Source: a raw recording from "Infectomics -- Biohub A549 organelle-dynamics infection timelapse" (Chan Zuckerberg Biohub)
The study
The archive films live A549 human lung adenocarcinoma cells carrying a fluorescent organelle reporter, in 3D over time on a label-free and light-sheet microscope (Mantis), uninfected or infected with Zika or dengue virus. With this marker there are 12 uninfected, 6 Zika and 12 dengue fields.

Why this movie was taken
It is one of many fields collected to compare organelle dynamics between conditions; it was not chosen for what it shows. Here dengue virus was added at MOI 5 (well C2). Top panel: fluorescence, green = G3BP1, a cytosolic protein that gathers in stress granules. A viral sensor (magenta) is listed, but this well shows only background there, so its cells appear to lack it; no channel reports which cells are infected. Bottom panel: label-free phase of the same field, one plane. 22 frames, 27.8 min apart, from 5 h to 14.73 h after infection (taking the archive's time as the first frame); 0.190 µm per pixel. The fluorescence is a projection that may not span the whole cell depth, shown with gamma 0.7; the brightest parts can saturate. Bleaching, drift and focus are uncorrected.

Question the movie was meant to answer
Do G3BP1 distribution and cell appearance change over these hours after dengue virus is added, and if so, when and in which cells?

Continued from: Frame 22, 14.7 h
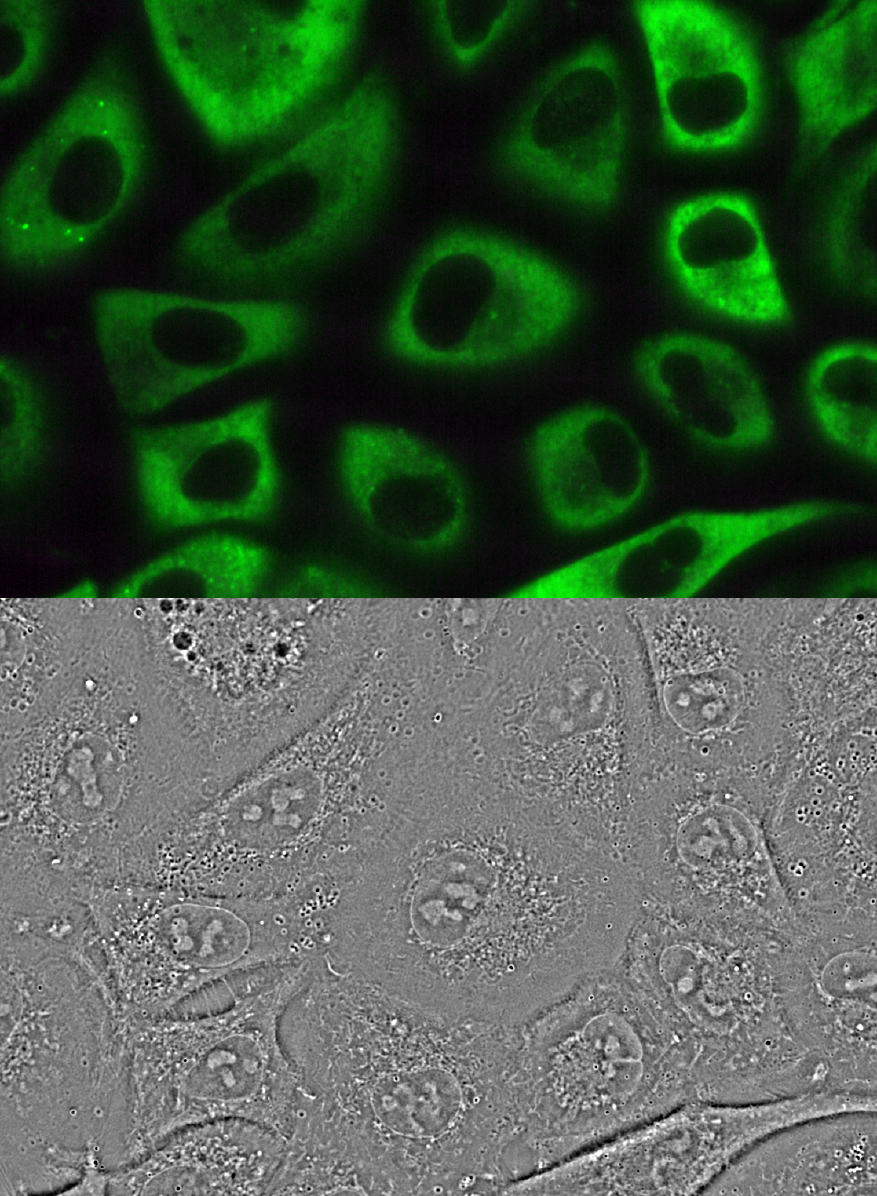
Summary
G3BP1 is a soluble cytosolic protein that condenses with mRNA when initiation stalls, and disperses when translation recovers. From 5 to 7.8 h, these A549 cells keep it dispersed, apart from stable perinuclear spots in a few. Similar spots occur in uninfected cells, so they are not a sign of infection. Granule episodes then start cell by cell: the lower-edge cell from 8.2 h (fine puncta, coarse by 8.7 h) to 9.6 h, its upper neighbour from 10.6 to 11.0 h, the upper-corner cell weakly from about 11.9 to 12.9 h, a lower-centre cell from about 12.9 h, and a left-side cell from 13.8 h. The first three return to nearly smooth cytosol within roughly 1 to 2 h; the last two still hold some puncta at 14.7 h, when the lower-edge cell, probably the first responder, becomes granular again. Such cycling fits an eIF2α kinase, perhaps PKR, opposed by GADD34–PP1, though neither was measured. Meanwhile, three cells divide (two around 8.2 to 8.7 h, one around 11.0 to 11.5 h), and others migrate, retract and spread. Nuclei and nucleoli remain largely intact outside division, without overt death.

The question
Partly. G3BP1 distribution does change after dengue virus is added, but in a minority of cells, four clearly and one probably, in turn, and with recovery in at least the first two. The clearest onsets lie at 8.2 to 8.7 h, 10.6 h, between 12.4 and 13.3 h, and at 13.8 h; among the frames above, 10.6 h shows the second responder, 11.9 h its recovery, and 14.7 h the left-side responder. Three uninfected fields from one well show no comparable burst of many bright cytoplasmic granules over the same hours, although one spreading cell there has puncta along its thin margin. Two other dengue fields of this well, which may overlap, contain granular cells from about 12.9 h. An association with dengue is therefore plausible, but one well per condition is too few to establish it. Cell appearance changes mainly through division, migration and contraction, with no shared cytopathic change. Without an infection readout, responders cannot be called infected or non-responders uninfected, and short episodes may fall between frames.

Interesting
1. Three clear responders (lower edge, its upper neighbour and lower centre) are close neighbours with staggered onsets, but the left-side and probable corner responders lie away from them. Local infection, shared lineage or a paracrine signal such as interferon raising PKR could explain the group; it could equally be chance (low confidence). Mapping onsets across all fields, then staining for dsRNA and blocking interferon receptors, would separate these.

2. The large cell at the top edge already has one low-index body in phase at 5 h, and more are visible between 7.8 and 14.7 h as the cell moves further into view; G3BP1 is excluded from matching round holes. They are probably fluid-filled vacuoles, perhaps macropinosomes or swollen endosomes (moderate confidence in vacuoles, low in origin or in a true increase). Uninfected cells also contain round G3BP1-free holes, so dengue need not be involved. Dextran uptake and LAMP1 labelling would test their origin.

3. The three dividing cells show no clear granule burst before or after mitosis, while the four clear responders do not divide in view. The probable corner responder had rounded up about an hour earlier, so it could be an exception if that was mitosis. Cycling cells may be less stressed or uninfected, but the sample is small (low confidence). A cell-cycle reporter combined with dengue antigen staining after imaging, plus an arsenite challenge, would distinguish absent stress from reduced ability to form granules.

